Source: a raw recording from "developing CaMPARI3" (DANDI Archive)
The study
CaMPARI is a fluorescent calcium sensor that violet light converts permanently from green to red while calcium is high. It also dims reversibly on binding calcium (opposite sign to GCaMP). To develop CaMPARI3, CaMPARI1 and candidate variants were expressed in mice with viral vectors and compared by two-photon imaging of living visual cortex.

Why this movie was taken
It is one of many recordings made to compare variants, and may be uneventful. Mouse phpV11-5 (P60) expresses CaMPARI1 variant 11 after retro-orbital injection of a PHP.N-capsid virus. Recorded during visual stimulation (type and timing not stored), 950 nm excitation, about 120 µm deep. Left: fluorescence; active neurons should darken. Right: same area, fall below each pixel's 85th percentile in this clip, in noise units (1 black, 12 white), so dimming appears white. 150 frames, 0-59.6 s, about 0.4 s apart; each averages 12 raw frames (30 Hz). Smoothed in time and space, more in space on the right. A 172x172 px crop of 512x512, enlarged 2-fold; crop and excerpt were chosen using the authors' traces, so not a random sample. No motion or bleaching correction; faint mottle is noise, and movement, bleaching, stray light or vessel shadows can also show. Scale not recorded; view may be rotated or mirrored.

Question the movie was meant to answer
Does this variant's fluorescence change during visual stimulation in living cortex, and if so where and when?

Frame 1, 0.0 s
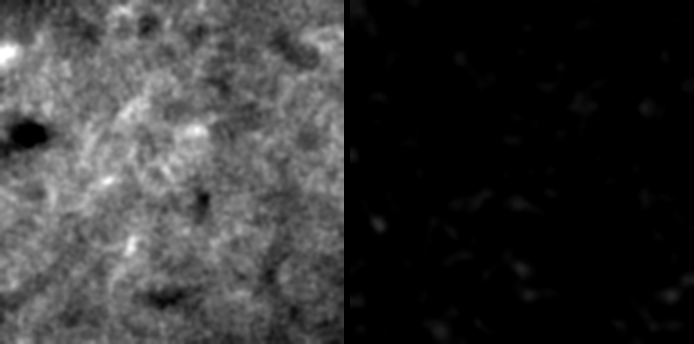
This is upper visual cortex of a living mouse, about 120 µm deep, probably near the border of layers 1 and 2/3. Here dendrites, axons and synapses form dense neuropil around scattered cell bodies and capillaries. Neurons carry CaMPARI1 variant 11, delivered by a blood-borne virus. When a visual input makes a neuron fire, voltage-gated channels and NMDA receptors admit calcium. Calcium binds the sensor's calmodulin domain and dims its green form, and the signal recovers as pumps and exchangers clear the calcium. Permanent conversion would need violet light, so the reversible dimming is what can be followed here.

The sensor fills a fine, nearly continuous meshwork, as expected for neuropil, with a few brighter spots and streaks that may be dendrites or strongly expressing processes. Few cell bodies stand out. The sharply dark oval near one edge lacks sensor and is probably a vessel in cross-section; the fainter dark patches could be vessels, unlabelled somata or nuclei.

The tissue starts near its bright, low-calcium reference: the dimming map is almost black, with only weak, scattered patches close to noise. That fits little synchronized activity, although later bleaching would also make the opening frame look comparatively bright. Whether a stimulus is on is unknown.

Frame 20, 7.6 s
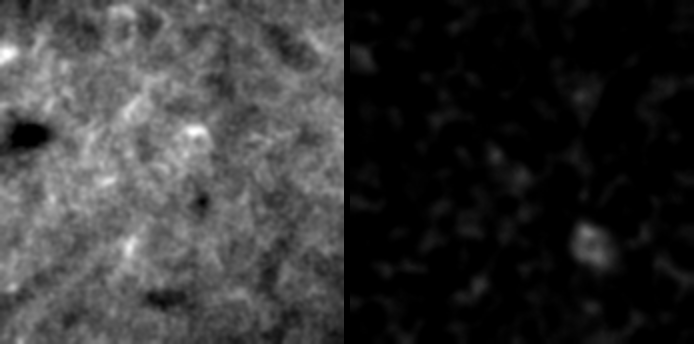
One neuron has probably just been active, and for the second time. Its sensor begins to dim at 6.4 s, falls about 8% below its resting level by 7.2 s and is barely recovering at 7.6 s. The dimming fills a compact patch beyond the small central dark gap, slightly weaker at its centre. It lies on a faint ring of sensor in the tissue, as expected for cytoplasm around a nucleus that holds little of it, so this is probably a cell body. A burst of action potentials would open voltage-gated calcium channels in the soma and load the sensor within about a second, matching this fast onset.

The same spot dimmed by about 5% around 2.0 s and recovered by about 2.8 s. That is a smaller response, but deeper than the fluctuations of similar-sized patches of neuropil. Bleaching would not be so local or reversible, and the vessel-like oval and bright processes hold their positions, so tissue movement is an unlikely cause.

The neuropil dims by only 1-2% around both events, evenly across the field, which could be weak shared synaptic calcium or a slight change in light. Without stimulus timing, the neuron's activity could be visually driven or spontaneous.

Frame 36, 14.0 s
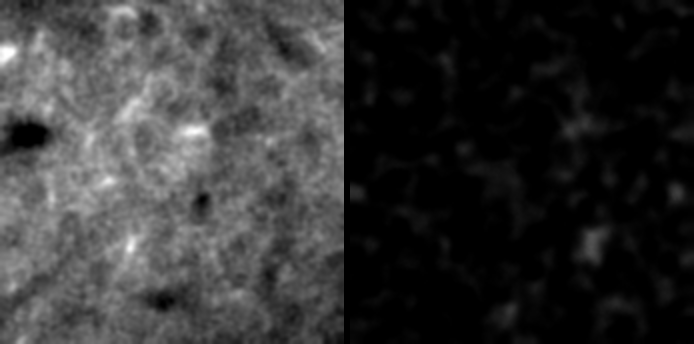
The neuron has recovered and is starting to become active again. After its low point at 7.2 s, half of the dimming reverses in about 1.2 s and nearly all by 9.6 s, and the sensor then stays near its bright reference until 13.6 s. That requires calcium to be pumped out or taken up into stores and to leave the calmodulin domain, so this variant reports a brief event reversibly. Purified CaMPARI1 releases calcium at 0.29 per second, a half-time of about 2.4 s [PMC6202339]; recovery here is quicker, so this variant may unbind faster, although rates in living neurons need not match those in solution. Full recovery also argues against bleaching.

By 14.0 s the cell-body-sized spot dims again, by several percent within one frame. The rise is still under way, so its size cannot yet be compared with the earlier responses. The three onsets come roughly 5-7 s apart, which would suit a repeated stimulus, but three events cannot establish a rhythm.

The surrounding neuropil dims slightly over the same frame, still too weakly to identify other active cells. Vessels and bright processes stay in place.

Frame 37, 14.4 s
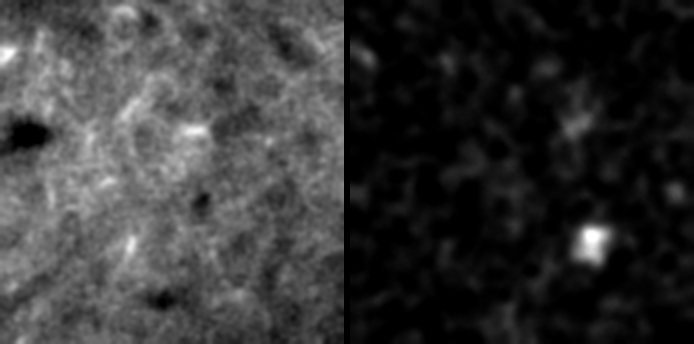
The neuron is in a strong calcium rise. By 14.4 s its cell-body-sized patch dims several times more than at 14.0 s, nearing the top of the noise scale at one end. A burst of closely spaced spikes would do this, each spike admitting calcium through voltage-gated channels faster than pumps and buffers remove it, so more sensor becomes calcium-bound.

The patch now looks filled and strongest at one end. That does not rule out a nucleus at its centre: the dimming map blurs fine structure and is close to its ceiling, while the tissue before the burst shows a ring of sensor here. A proximal dendrite could still contribute.

The neuropil dims at the same moment, by roughly 2% across the whole field, far less than the neuron. Shared synaptic input to many fine dendrites and axons could do this, as could a small field-wide change in light. A weaker patch near the bright central process deepens too, but it has lain slightly below its reference since about 1.2 s, so it is poor evidence for a second active cell. The neuron's two larger responses are about 7 s apart, compatible with repeated visual drive or spontaneous bursts.

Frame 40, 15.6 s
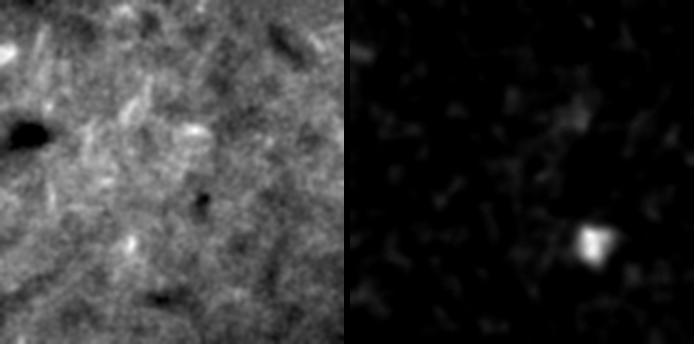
The neuron's calcium peaks around 14.8-15.2 s and has begun to fall. Its sensor is then about 18% dimmer than at rest, with the map at the top of its scale, and has recovered slightly by 15.6 s while most of the response remains. The rise took about a second, whereas the decline starts slowly. Continued spiking could hold calcium up against the pumps, and slow unbinding from the sensor would add to the delay. The footprint stays compact and cell-body-sized, with no dimming traced into neighbouring dendrites, whose signals may be too weak or out of focus.

The neuropil reaches its own low point at the same time, about 2% dimmer everywhere, and has recovered about half of that by 15.6 s. Its timing makes shared input to the neuron and its surroundings possible, but a field-wide change in light would look similar. The neuron's dimming, measured against the tissue around it, is far too deep to come from that source.

Fine structure also departs slightly from its usual pattern at 14.8 s, so a small movement may add something. It could explain the bright spot at the tissue edge, which dims and recovers in step with the neuropil. The weak patch near the bright central process eases but does not vanish.

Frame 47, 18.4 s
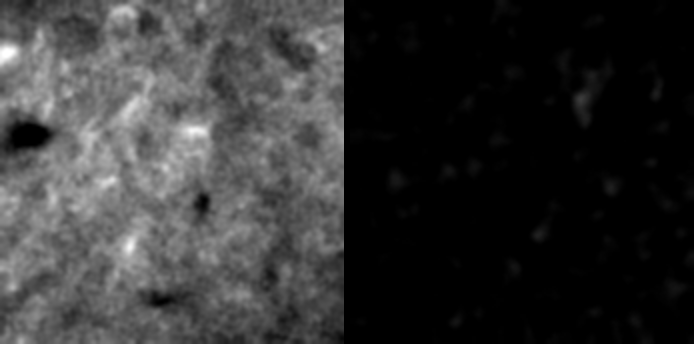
The neuron has cleared its calcium load, and its sensor is back in the bright state. Half of the dimming is reversed about 1.6 s after the 14.8 s peak, it is barely above noise at 17.6 s, and it is gone by 18.0 s, about 3 s after the peak. The smaller 7.2 s response took about 1.2 s to reverse halfway and 2.4 s to clear, so the larger load takes only modestly longer. Busier pumps and buffers, or spiking that continued early in the decay, could account for the difference. Complete reversal means this response left no lasting loss of sensor.

As it fades, the patch breaks into a crescent with a weaker interior. That fits cytoplasm around a nucleus, although noise could also break up so weak a signal.

The neuropil returns to its bright reference together with the neuron. A faint, tapering signal near the bright central process remains, about as weak as before the burst. A standing difference from its reference, caused by slow drift in focus, bleaching or a vessel shadow, explains that better than activity in a soma or dendrite.

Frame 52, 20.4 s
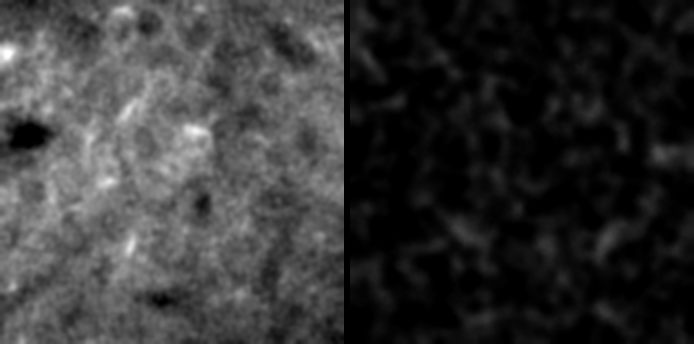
The neuropil dims as a whole, by about 2%, while the first neuron stays at rest. The change starts around 19.2 s, deepens through 20.4 s and reaches every part of the field, appearing as a patchy mesh. Many axons and dendrites receiving input together, during arousal or a visual stimulus, could raise calcium this broadly; in mouse visual cortex, neuropil signals are coherent over at least 200 µm [PMC5519560]. A small drop in excitation or detected light would look much the same, because brighter tissue loses more and the dark vessel-like oval is unchanged.

A shift of the imaging plane is less likely. The tissue does not slide sideways, and its fine structure matches its usual pattern as well as before. The small central gap does look paler, but other dark profiles do not brighten with it.

The first neuron dims no more than its surroundings, so this is not another burst, and a curved patch on its side of the gap resembles patches elsewhere. Unlike at 14.8 s, the neuropil has now dimmed without it. Neither the animal's behaviour nor stimulus timing is recorded here.

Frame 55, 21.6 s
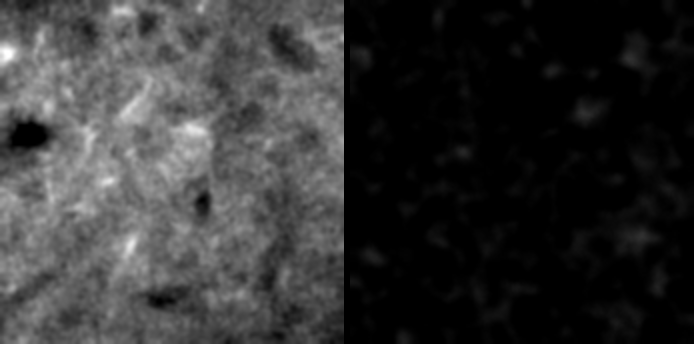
The neuropil is recovering toward its bright, low-calcium reference. About half of the dimming seen at 20.4 s is reversed by 21.2 s and two thirds by 21.6 s, over the whole field. Pumps clearing a weak calcium rise from many fine processes would do this within about a second, but a field-wide light fluctuation ending would give the same course. The small central gap darkens again by 21.2 s; this one feature would suit a little movement, but the rest of the tissue keeps its fine structure and position.

The first neuron stays at rest: the curved patch on its side of the gap breaks up and fades, so no new burst is supported, even though about 7 s have passed since the last onset. That weakens the suggestion of a regular rhythm.

The small tapering patch beyond the bright central process is still there, at about the strength it has had for most of the movie so far. Its steadiness while everything else rises and falls favours a standing offset in brightness over calcium.

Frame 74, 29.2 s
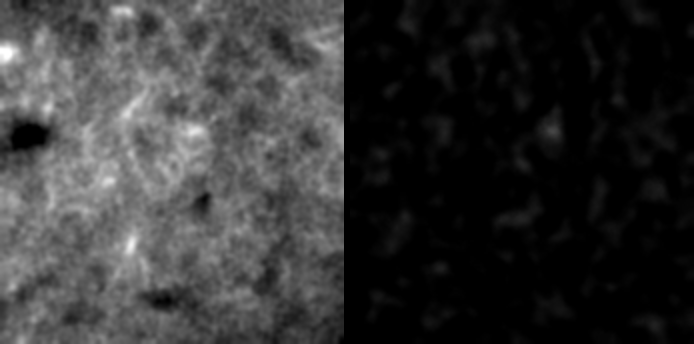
The tissue around the bright central process changes state, and local displacement explains this better than a calcium event. Between 24.8 and 26.0 s the process loses about 6% of its brightness and stays near that lower level through 29.2 s. The dimming map shows a compact patch there from 25.2 s that weakens at 26.8 s and strengthens again at 28.0 s, but it never returns to rest, so these are wobbles on a step rather than two separate responses. Over the same seconds, tissue just beyond the process brightens by about 4%, and the tapering patch there disappears. Calcium would dim the sensor without making its neighbour brighter. A process slipping slightly out of the plane while other tissue comes into view would do both. Continued calcium entry into a dendrite cannot be excluded for the dimmer half alone.

The rest of the field neither slides nor changes its fine structure measurably, so the change is local. The neuropil dims weakly everywhere around 28.4 s, by about 1%.

The first neuron shows no clear response some 15 s after its large burst began, further weakening a regular 7 s rhythm.

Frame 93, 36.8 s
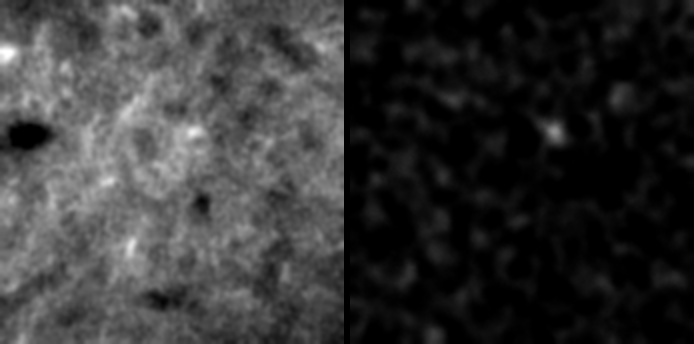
The first neuron has probably had another calcium rise. Its sensor begins to dim at 31.2 s, is about 6% below rest at 31.6-32.0 s, is half recovered about a second later and returns to rest by 34.0 s. The soma-sized patch falls on the same ring-like cell body as the earlier responses, so the same neuron is more likely than a neighbour. Its depth resembles the 2.0 s event and is far less than at 14.8 s, as a short burst of spikes would give. The neuropil stays quiet around it, which leaves little room for movement or a change in light.

The process at the field's centre keeps the lower brightness it took on around 25 s. It brightens a little near 34.0 s and falls back by 36.8 s, a change of a few percent such as other bright structures also show, so it gives no evidence of repeated calcium entry.

From 35.6 s the neuropil dims by about 1% across the field without sideways movement or loss of fine structure; weak shared calcium and a light fluctuation remain the candidates. A new weak, rounded patch nearby could be a cell, but needs to persist.

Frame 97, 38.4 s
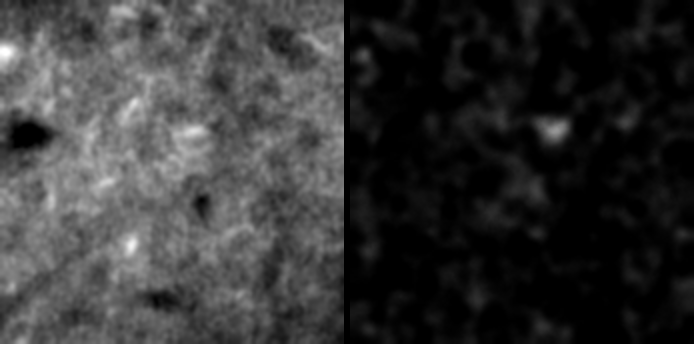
No new burst of activity stands out. The neuropil's weak dimming eases by 37.6 s and returns by 38.4 s, a change of less than 1% over the whole field that appears strongest between the bright central process and the small gap. The tissue keeps its position and fine structure over these frames, so movement in depth is not needed to explain it. Weak, fluctuating synaptic calcium in many fine processes could do this, as could a small change in light.

The site at the central process stays dim on the map throughout, because the process still has the lower brightness it took on around 25 s. Against the surrounding tissue it changes by only about 1%, so the patch's broader outline is not evidence of new calcium entry. A rounded profile with a darker centre beside the process, perhaps a cell body around its nucleus, varies in contrast within noise.

The weak rounded patch I flagged as a possible cell breaks up by 37.6 s, leaving only a faint remnant, so it is unsupported as an active neuron. The first neuron's site remains quiet, consistent with low calcium.

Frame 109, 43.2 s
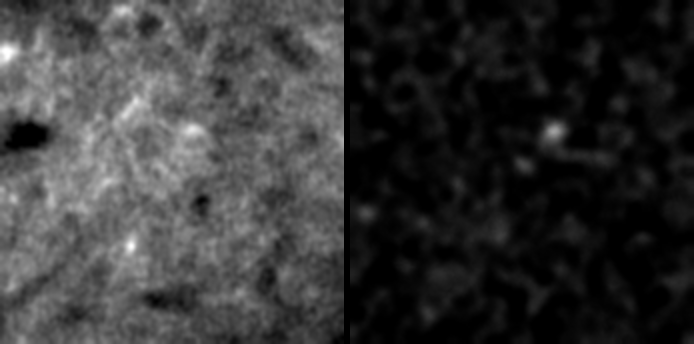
The site at the bright central process brightens and dims once more, but not enough to establish a calcium event. Measured against surrounding tissue, the process gains about 4% between 39.6 and 40.8 s, loses about 7% by 42.4 s and has regained half of that by 43.2 s. A few spikes or synaptic inputs to a dendrite could produce such a transient, and this is the deepest one here so far. However, other bright structures in the field wander by similar amounts around their own slower trends, and all of this rides on the step down around 25 s that came with brightening next door. A thin structure slipping slightly in and out of the plane is at least as good an explanation.

The neuropil is not fully quiet meanwhile: it dims by about 1% across the field near 41.6 s, recovers partly and is dimming again by 43.2 s.

At 43.2 s a faint streak leads away from the site and a small spot appears on the rim of the adjoining rounded profile. They could be connected dendrites, but both are near noise. The first neuron stays at rest.

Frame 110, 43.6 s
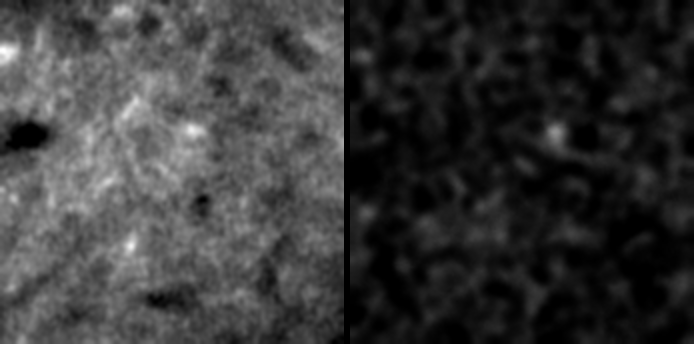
The neuropil is dimming across the whole field, about 2% below its level a second earlier, and the fall is still under way at 43.6 s. It is most obvious as a loose band on both sides of the small gap, but all parts of the field take part. The gap, vessels and bright processes keep their shape and position, so a small tissue movement is not the likely cause. Many fine axons and dendrites sharing a synaptic calcium rise would fit, as would a brief drop in excitation or detected light; the sensor alone cannot separate them.

The first neuron does not join in: its cell body dims no more than the tissue around it, and the faint arc near its site is part of the general mottle. If the dimming is calcium, it is input or activity that leaves this neuron unresponsive.

The central process regains brightness relative to its surroundings, completing the return from its 42.4 s low. Calcium clearance or a slight local shift could produce that. The streak blurs and the rim spot stretches and fades, so neither gains support as a connected dendrite.

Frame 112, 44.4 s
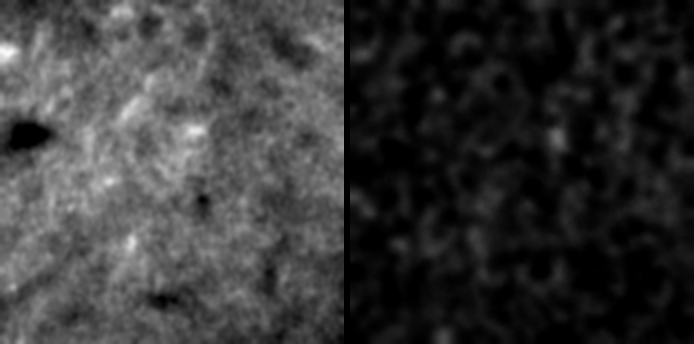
The neuropil passes through its dimmest moment of the recording so far and begins to recover. The field-wide dimming bottoms out at about 44.0 s, roughly 2% below its level at 42.4 s, and about a quarter of it is reversed by 44.4 s. Its time course, down in under two seconds and turning back within another, would suit a shared calcium rise in fine processes being cleared by pumps and exchangers. A fluctuation in light could follow the same course, and the tissue again keeps its structure and position.

The central process is now as bright against its surroundings as at any time since about 25 s, so whatever dimmed it at 42.4 s has reversed within about 2 s. What remains on the map there is mainly the older step down in brightness. The streak and rim spot do not persist, which removes the case for connected active dendrites.

The first neuron remains at rest: the faint arc near its site never grows into a cell-body-sized response. A new spot at the tissue edge is too weak and brief to interpret.

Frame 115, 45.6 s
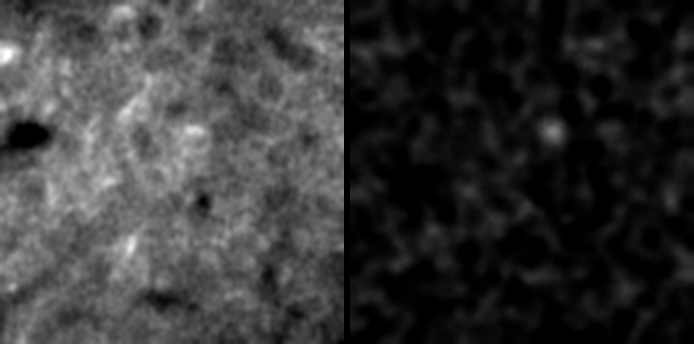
The central process dims a little again, and nothing marks this as a new calcium event. Its brightness against the surrounding tissue slips by about 4% between 44.4 and 45.6 s, the size of wander that other bright structures show, and the map's patch becomes rounder and fuller. A few spikes or synaptic inputs arriving in a dendrite could do this, but so could a slight local shift of a thin structure. The adjoining rounded profile's rim and darker centre come and go within noise, and do not decide the matter.

The neuropil is not quiet: it has recovered only about half of its 44.0 s dimming, and it stays about 1% below its level at 42.4 s through 45.6 s. That sustained, field-wide shortfall could be continuing weak activity in fine processes or less light, and it makes every patch on the map look slightly stronger.

The first neuron stays at rest. A faint spot near the small gap and a short streak farther off peak around 45.2 s and fade, too near noise to count as active cells.

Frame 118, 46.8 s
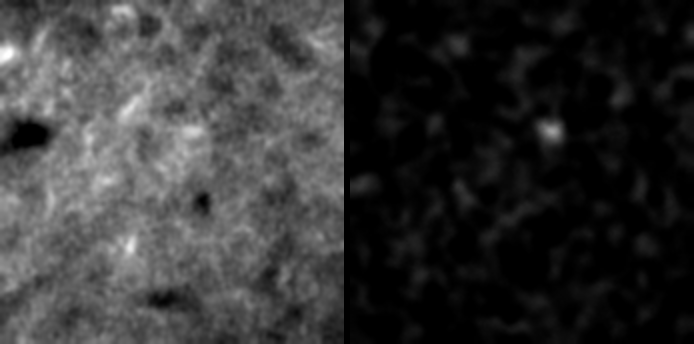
The central process dims slightly further and then holds, while the neuropil recovers around it. Against the surrounding tissue the process loses another 2% or so by 46.4 s and is level at 46.8 s, and the patch becomes more compact without spreading along the process. Continuing spikes or synaptic input could hold calcium in a small dendritic segment by matching the rate at which pumps remove it. But the change is small, it lies within the range the process has covered since about 25 s, and a slight displacement of this bright structure could produce the same plateau.

The neuropil brightens by about 1% between 45.6 and 46.8 s, so the two do not move together. That argues against a field-wide change in light as the cause at this site, but not against local displacement. The small gap and the large vessel-like oval keep their outlines.

The first neuron remains at rest. A faint spot beyond the rounded profile strengthens by 46.8 s but is too near noise to call activity.

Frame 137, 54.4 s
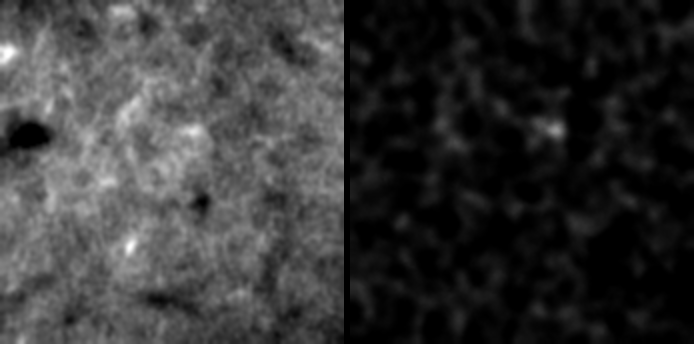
The cortex stays mostly quiet, and the slight dimming at the bright central process does not last. The process regains about 4% by 48.0 s and then wanders by a few percent, without a transient that stands out from other bright structures. At 50.4-50.8 s the map's patch is broader and weaker, as if a small soma beside the process had dimmed, but the change is too small to claim. The site never returns to its opening brightness, which suits the lasting local change around 25 s better than repeated activity.

A soma-sized patch between the process and the large vessel-like oval dims from 52.0 s, reaches about 4% at 52.8 s and is partly recovered by 54.4 s. It could be a second cell with a brief calcium rise, but it is only just outside the neuropil's ordinary fluctuations and is seen once.

The neuropil is bright and quiet from 48.4 to 51.2 s, then dims by 1-2% across the field around 52.4 s and again around 54.4 s. Structure changes little, apart from a very small sideways shift beginning at 54.4 s. A faint arc near the first neuron does not support a new burst.

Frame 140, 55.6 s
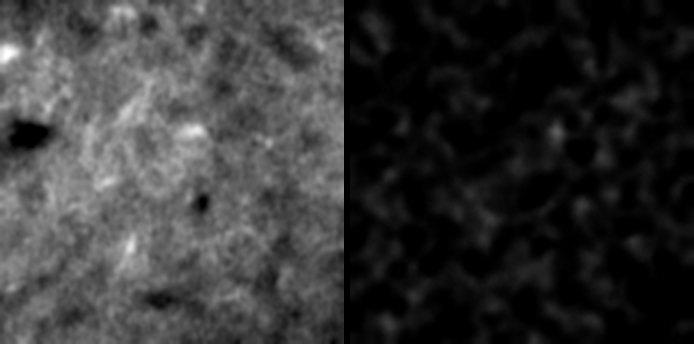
The bright central process recovers slightly, and no neuron shows a new burst. Against the surrounding tissue the process gains about 3% between 54.4 and 55.6 s, leaving a weak remnant on the map that mostly reflects its lower brightness since about 25 s. Calcium clearing from a small dendrite could follow this course. So could displacement: around 54.8 s the tissue makes its largest sideways shift of the recording so far, and it is returning by 55.6 s. That shift is tiny, much smaller than the process is wide, but a thin bright structure is the most sensitive to it. The small gap hardly changes in brightness, so a larger change of plane is unsupported.

The neuropil changes little overall over this second.

At 54.8 s a faint streak runs from the site toward a spot on the adjoining profile's rim, much like the one at 43.2 s. Its return makes a real structure there, perhaps a thin dendrite, somewhat more likely, though a shifting rim could repeat too.

The first neuron stays at rest: the faint arc breaks up, leaving a spot near noise.

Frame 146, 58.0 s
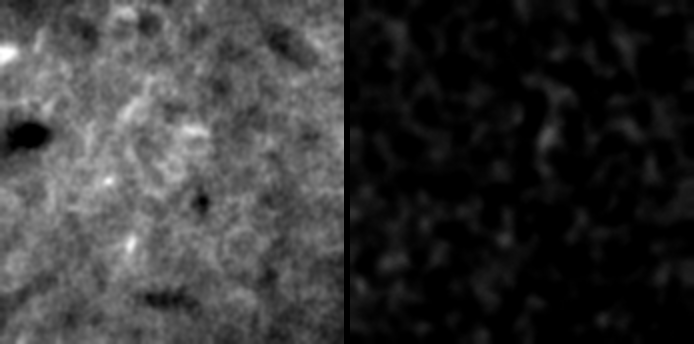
The neurons show no new burst, and the tissue stays close to its resting brightness. The central process varies by only about 1-2% between 55.6 and 58.0 s and is as bright against its surroundings at 57.2 s as at almost any time since about 25 s. The faint curved band that replaces the compact patch by 57.6-58.0 s is therefore a weak remnant near noise, not a calcium rise spreading along a dendrite.

The ring-like profile beyond the small gap, which looks clear at 58.0 s, lies exactly where the first neuron's responses occurred. It has been present at similar contrast throughout, so it is that neuron's cell body: sensor-filled cytoplasm around a nucleus that holds little, and not a new cell moving into focus. Its brightness shows no response here, consistent with low calcium.

The neuropil is slightly dimmer around 56.4 s and brighter again by 57.2 s, a field-wide change of under 1%, with no measurable slide or change of fine structure. The spot on the adjoining profile's rim dims by about 4% at 56.0-56.4 s and fades without a streak, so the case for a connected dendrite gains nothing.

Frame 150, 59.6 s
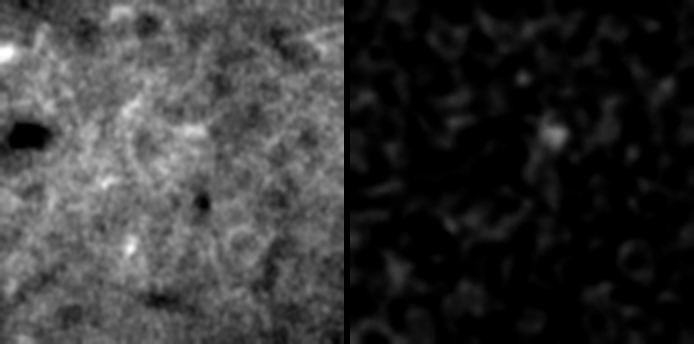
The movie ends with the first neuron at rest and only a small change at the bright central process. The process loses about 3% against its surroundings between 58.0 and 59.2 s, and the map's curved band contracts into a compact patch. Calcium entering a small dendritic segment could rise and hold this way, but the change is within the wander shown since about 25 s. Slight local displacement remains at least as likely. Faint tails beside the patch stay too close to noise to show calcium spreading along a dendrite. Vessels and the main processes keep their place.

The first neuron's cell body is clear as a ring of sensor around a darker nucleus, with no dimming of its own. Its responses remain the best evidence that this variant reports calcium reversibly in living cortex: about 5% at 2.0 s, 8% at 7.2 s, 18% at 14.8 s and 6% at 32.0 s, each followed by full recovery. No response follows in the remaining 27 s. Without stimulus timing, none can be assigned to vision, and activity at the central process remains unproven.

